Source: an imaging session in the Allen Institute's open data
# A fifth of the cells in upper visual cortex are busiest between the gratings

A bold moving grating is supposed to excite the primary visual cortex, and a plain grey screen is supposed to let it rest. In this mouse, that held for excitatory cells 270 µm below the surface, above all while she ran. Closer to the surface, gratings mostly changed which cells were active. One set came on, another went off, and the total did not rise.

The cells that went off were a fifth of all those recorded, and a few were among the most active of all. Their activity on the empty screen had structure: it depended on whether the mouse was running and on where her eye pointed. Cells at every depth also marked jumps of the eye. These results come from one session in one animal, and the mechanisms offered for them are inferences.

## The circuit and the experiment

Signals from the eye reach primary visual cortex (V1) through the thalamus and arrive mainly in layer 4. They pass upward to the pyramidal cells of layers 2 and 3, which send them on to other cortical areas. The dendrites of those cells reach into layer 1, where they meet feedback from other cortex and input from the pulvinar, a higher thalamic nucleus. Local inhibitory cells regulate how much each source counts.

The mouse, a female of 137 days, carried the calcium indicator GCaMP6f in upper-layer excitatory cells of the Cux2 line. A two-photon microscope followed 692 cell bodies for 68 minutes at four sites in V1, taking about 11 images per second. Of these cells, 461 lay at 130–158 µm (called superficial here), 118 at 230 µm and 113 at 270 µm (called deep). The deep cells probably belong to lower layer 3 or its border with layer 4. The focus drifted by 12–20 µm, about a cell's width, over the session. An "event" below is a calcium transient that stands clear of the noise, most likely a short burst of spikes.

The mouse was head-fixed on a running disc and had no task. Small patches first mapped the visual field for ten minutes. Then came 1,500 large drifting gratings at 80% contrast, each lasting one second and followed by 1.25 seconds of grey. There were 100 kinds, combining four directions, five stripe widths and five drift rates. The logged stimulus times ran one second late, as the cells, the pupil and the running speed all showed, and the timings here allow for that.

In 57% of cells, events distinguished among the gratings, and a fifth to a third had a measurable receptive field. One site viewed the middle of the mapped field and three viewed its sides, spanning roughly 75 degrees. The mouse ran for two thirds of the session, typically near 30 cm/s, and took one rest of about twelve minutes.

## What gratings switch on and off

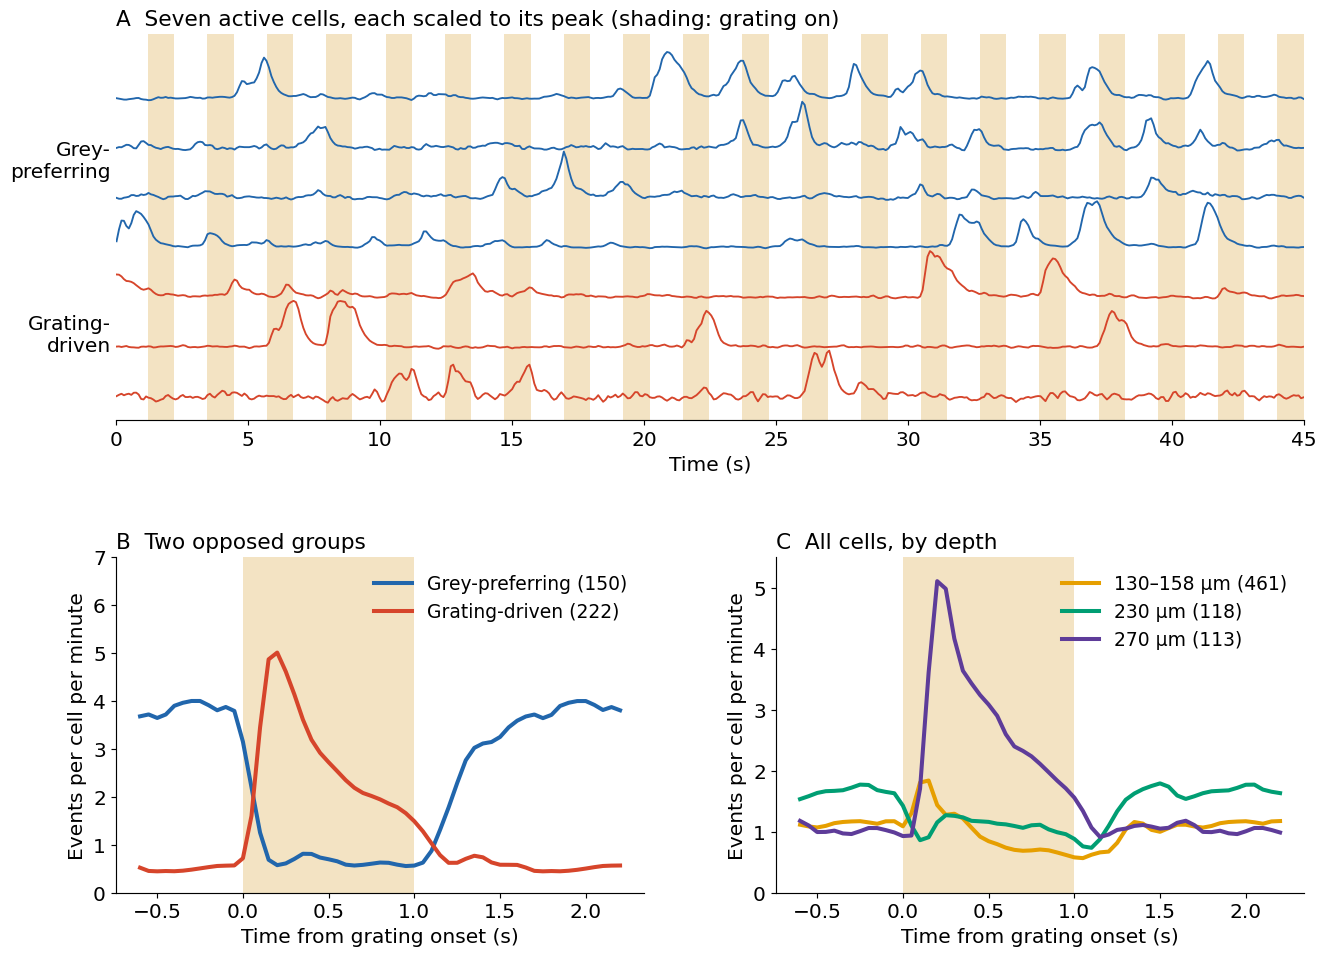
**1. A fifth of the cells work on grey, and gratings suppress them.** Gratings lowered the event rate of 150 cells (22%) and raised that of 222 (32%). The first group, called grey-preferring here, averaged 3.7 events per minute on grey and 0.66 during gratings, a fall of 82%. The fall was nearly complete within 0.15 seconds and lasted as long as the grating. Activity was halfway back about a quarter of a second after the grating ended (panel B).

The suppression was broad. Every one of the 100 gratings held the group below its grey rate, although about one cell in six had a favourite grating that excited it. The suppression was also dependable: of 103 cells identified on half the trials, 102 were suppressed on the other half. It occurred at rest as well as during running, and on trials without an eye movement. The coarsest gratings widened the pupil slightly and fine ones narrowed it, yet both suppressed these cells. In 126 of the 150, the dip was visible even before removing the glow of the surrounding tissue.

The activity on grey was more than a rebound from each grating. When the gratings ended and the screen stayed blank for a minute, the group carried on at about 3 events per minute, close to its rate in the preceding short gaps. Across the grating period these cells supplied 38% of all events and 47% of the summed event signal, partly because suppression shows only in cells that are already active. Ten cells produced half of the group's signal.

Inhibition is the probable cause. In other mice, Millman and colleagues (2020, eLife) found that somatostatin-expressing inhibitory cells prefer high contrast, while layer 2/3 cells of this same Cux2 line respond more to low contrast than to high. Outright suppression was rare in their pyramidal cells, however. A large, strong grating may recruit broad inhibition, which only the best-matched pyramidal cells overcome. No inhibitory cells were identified here, and a withdrawal of excitation could look the same.

**2. Only the deep cells become busier overall.** On grey, superficial and deep cells were equally active, at about 1.1 events per minute. Gratings raised the deep cells to 2.8. Superficial cells gave a brief onset response peaking near 1.8, sank to about 0.7 in the second half of the grating, and averaged 0.97 overall (panel C). Gratings drove 58% of deep cells but only 29% of superficial cells. Grey-preferring cells supplied 59% of the superficial signal and less than 9% of the deep signal.

The change was not a smooth gradient. The single plane at 230 µm, at a different site from the deep cells, fell from 1.7 to 1.1 events per minute and had the largest share of grey-preferring cells, 38%, compared with 20% superficially and 12% at 270 µm. The small net decrease near the surface is fragile. It appeared in three of four planes and turned into a small increase without the ten strongest grey-preferring cells. The firm result, seen at both sites with deep cells, is that gratings nearly tripled the deep event rate and did not raise the rate directly above.

Lower cells also favoured finer detail. Among tuned cells outside the grey-preferring group, 48% of those at 230–270 µm preferred the two finest stripe widths (0.16 and 0.32 cycles per degree), against 25% of superficial cells. The shift had the same sign at all three sites with two usable depths, but was statistically firm at only one.

O'Herron and colleagues (2020, eNeuro) reported that the fraction of visually responsive cells nearly doubles from upper layer 2 to layer 4. This session agrees, and suggests that some upper cells which fail to be excited are being actively suppressed. Deep cells probably receive enough input from layer 4 and the thalamus to outrun the inhibition that a grating recruits. Fewer cells were detectable at depth, which could favour responsive ones, although their equal activity on grey argues against a simple bias towards busy cells.

## What the cells follow when the screen is empty

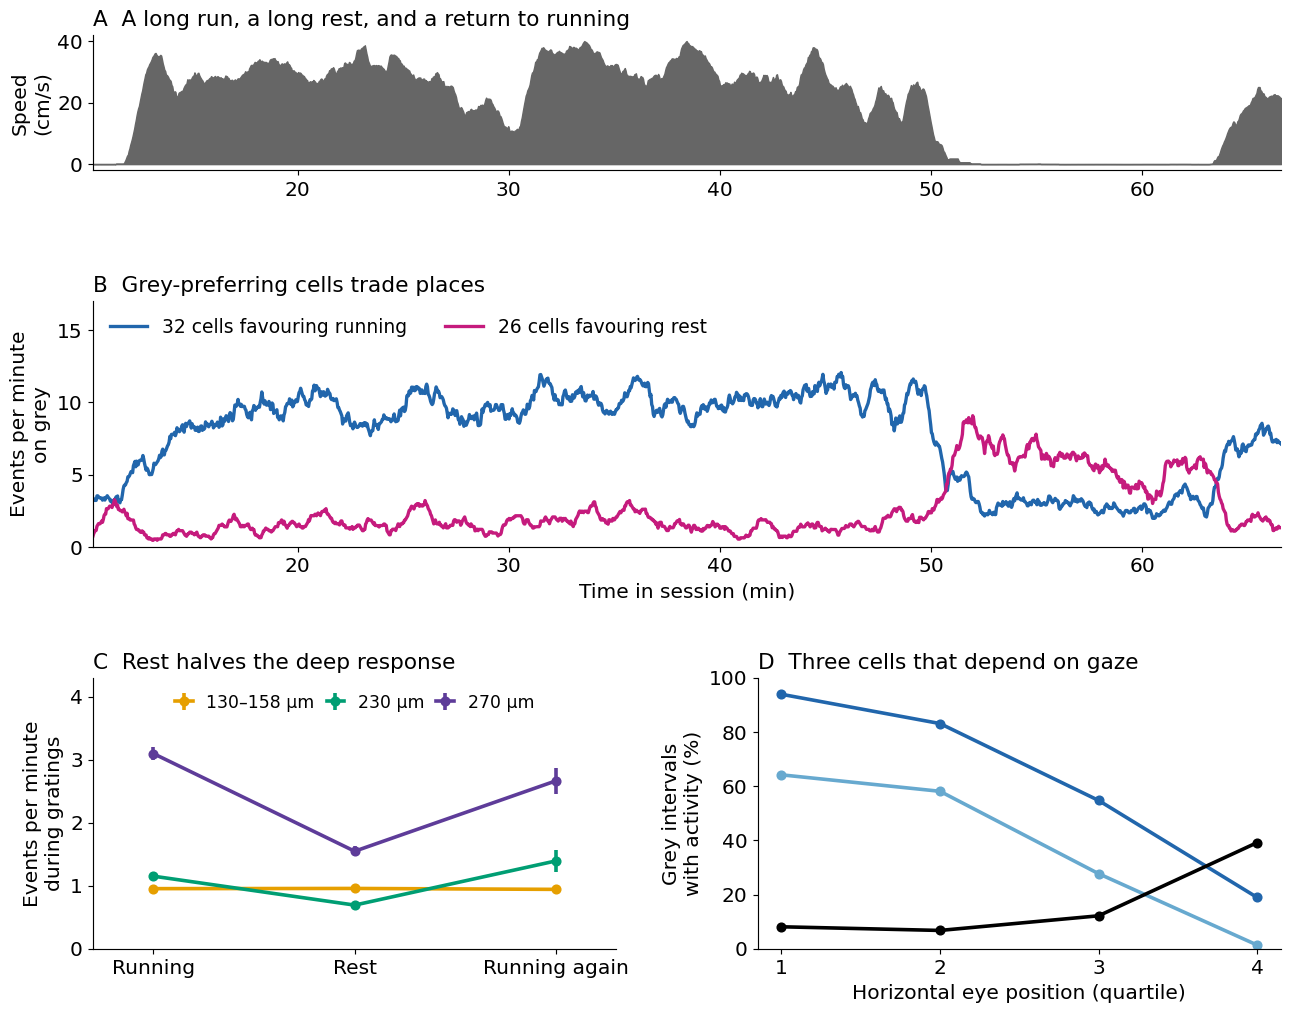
**3. Running and rest use different grey-preferring cells.** When the mouse settled into her long rest, her pupil shrank by about 40% in diameter. The grey-preferring group as a whole slowed only modestly, from about 4 to 3 events per minute. That average concealed an exchange (panels A and B). Among the clearest cases, 32 cells fell from 10.6 to 2.8 events per minute, while 26 others rose from 1.3 to 5.8.

When she ran again, in a stretch that played no part in sorting the cells into these two sets, they returned to 7.9 and 1.7. Slow drift of the microscope would not reverse in step with behaviour. Nor did the direction of gaze explain the exchange, since it survived when eye position was matched between states. The ranking of cells from most to least active was stable within a state (correlation 0.83–0.88) and much less so across states (0.42).

Rest also weakened the response to gratings, most of all at depth. Deep cells went from 3.1 events per minute to 1.6, barely above their resting rate on grey, and back to 2.7. The superficial rate stayed near 0.95 throughout (panel C). Superficial cells were not immune: tuned cells there gave 1.9 times more signal to their preferred gratings during running, compared with 2.8 times at depth.

One observation complicates this. During a two-minute pause at the very start of the gratings, the running-favouring cells were quiet, as expected. Yet the deep response was strong, at 3.3 events per minute, and the rest-favouring cells reached only 2.2. The pupil was almost as small as in the long rest, so neither stillness nor a small pupil was enough. The newness of the first gratings may have masked the effect.

Dipoppa and colleagues (2018, Neuron) found that running has weak and diverse effects on pyramidal cells viewing grey, along with strong effects on inhibitory cells. Here a weak average effect hid fourfold changes in opposite directions. A plausible mechanism is that running or arousal redistributes inhibition, releasing some pyramidal cells and restraining others.

**4. Some grey-preferring cells depend on where the eye points.** With the mouse running and her eye steady, horizontal eye position predicted the grey-screen activity of 36 of the 150 cells. Chance would give one or two. The relation held after allowing for speed, pupil size, time in the session and the preceding grating. Twenty cells favoured one side and sixteen the other.

In the strongest cases gaze acted almost as a switch (panel D). One cell was active in 94% of grey intervals with the eye towards one end of its range and in 19% at the other end. A second went from 64% to 1%. Most effects were much smaller, and they were not unique to this group: 32 of the 222 grating-driven cells showed them too.

There are two readings. The cells might receive an internal signal about eye position or the posture that goes with it. Or the grey screen may not be empty to them. A monitor has edges and faint gradients of brightness, and a shift of gaze moves these into or out of a receptive field. My guess is that at least some grey-preferring cells are sensitive detectors of such faint structure, and that high contrast shuts them down. A recording in darkness would separate the two readings.

## Eye movements and what precedes them

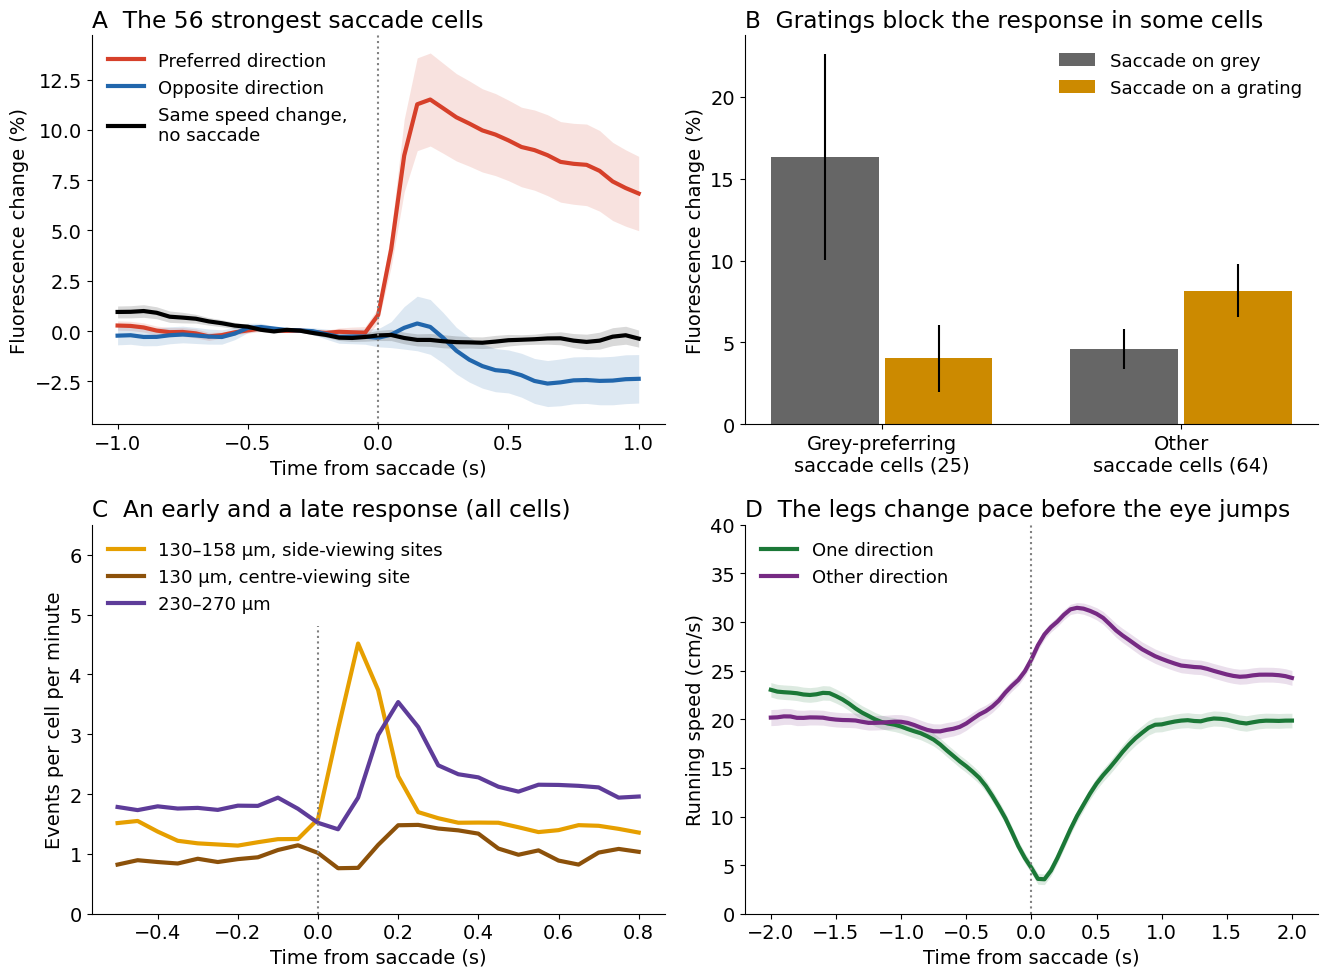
**5. Cells at every depth mark saccades and their direction.** The mouse made about 700 saccades, which are rapid and here almost entirely horizontal jumps of the eye. They came at 14 per minute during her long run and less than one per minute during the rest. Eighty-nine cells (13%) gave extra events in the following half second, and 65 of those clearly distinguished the two directions.

The 56 strongest responders, picked on half the saccades and measured on the other half, brightened by about 10% after a saccade in their preferred direction and by almost nothing after the opposite one (panel A). Matching changes in running speed without a saccade produced no response, which argues against locomotion or its jolting of the brain as the cause. Single cells were unreliable reporters. The median saccade cell gave an event on 7% of its preferred saccades, and the best on about half.

The response did not need stripes sweeping over the retina, but the screen mattered (panel B). Twenty-five saccade cells were also grey-preferring, roughly the overlap expected by chance. They brightened by 16% after saccades on grey and only 4% on a grating. The other 64 leaned the opposite way, with 5% on grey and 8% on a grating.

Saccade cells were about equally common superficially (13%) and at 230–270 µm (12%). What differed was timing (panel C). At the three side-viewing sites, the superficial event rate more than tripled, peaking 0.1 seconds after the saccade. The lower cells doubled their rate and peaked about 0.1 seconds later. Superficial cells at the centre-viewing site gave only the late response, so the early burst depended on location as well as depth.

Miura and Scanziani (2022, Nature) showed that the pulvinar sends V1 a direction-specific saccade signal that persists when the retina is silenced and enters through the upper layers. That input is one possible source here. However, their responses grew with depth and began before the eye moved, neither of which was evident in these slower calcium signals. The early burst could instead be visual, since it arose at the sites where a saccade might sweep the screen's edge across receptive fields.

**6. The body announces a saccade better than V1 does.** The two saccade directions belonged to different manoeuvres (panel D). In the second before a saccade one way, the mouse braked from 20 to about 5 cm/s, and 86% of such saccades were preceded by slowing. Before a saccade the other way she accelerated from 20 to about 26 cm/s. Nearly two thirds of the direction-selective cells preferred the saccade that came with braking.

About a third of a second before the eye moved, the cell population predicted its direction with a score of 0.74, on a scale where 0.5 is chance and 1 is perfect. Running alone scored 0.82. With eye position and pupil size it scored 0.94, partly because saccades tend to reverse the previous one, and adding the cells brought no improvement. Just after the saccade, the cells alone scored 0.97. They gave a clear account of the completed movement and no sign of advance knowledge beyond what the body already showed.

Head-fixed mice make saccades when they try to turn their heads (Meyer, O'Keefe and Poort, 2020, Current Biology). The braking and surging may therefore be attempted turns in opposite directions, which a disc would register as opposite changes of speed. Head forces were not measured, so this remains a guess.

The gratings moved the mouse too. When already running, she began to speed up about 0.15 seconds after a grating appeared, gaining 7 cm/s for the slowest drift rate and under 1 cm/s for the fastest. Averaged over all gratings, the gain faded from 7 cm/s early in the session to about 2 cm/s late. It resembles an orienting reaction that habituates, and it means that a grating response in a running animal can include a motor component.

## How seldom each cell speaks

**7. Events are rare and very unequal, and most unresponsive cells are nearly silent.** The median cell produced 0.7 events per minute and spent about 1% of the session in one. A typical event raised fluorescence by 42% and stayed above half its peak for about half a second. One event in a hundred exceeded 500%, and the largest tenth carried 56% of the summed signal. Isolated spikes probably went undetected, so these rates describe bursts more than total firing.

During a typical grating just 14 of the 692 cells gave an event, against 13 in a second of grey. Even its best grating drew an event from the median tuned cell on only 29% of repeats. Nevertheless, the population's activity on a single trial identified which of the 100 gratings had been shown 58% of the time, where chance is 1%. Matched sets of 113 cells achieved 33% at depth and 19% near the surface. A high threshold for bursting, held in place by inhibition, would yield such a code, in which events are rare but each says a lot.

Some 148 cells (21%) showed no clear relation to gratings or patches, though counting fainter signals halves that number. They made up 27% of superficial cells and 7% of deep cells. Their median was nine events in the whole session, against 66 for the others, so for many there was too little activity to reveal a preference. Fewer than thirty had 30 events or more, and only a handful responded to saccades. The rest may need natural scenes, lower contrast or the four motion directions that were never shown. Cells that never fired would mostly have escaped detection.

Taken together, the findings suggest that depth matters even within the upper layers of this mouse's V1. Cells at 270 µm reported the pattern on the screen most strongly, especially during running. Above them, a sparser report shared the tissue with cells whose activity on grey followed running, gaze and eye movements. A strong pattern suppressed both their ongoing activity and most of their saccade response. For these cells, the grey screen that usually serves as a baseline was an active condition of its own.

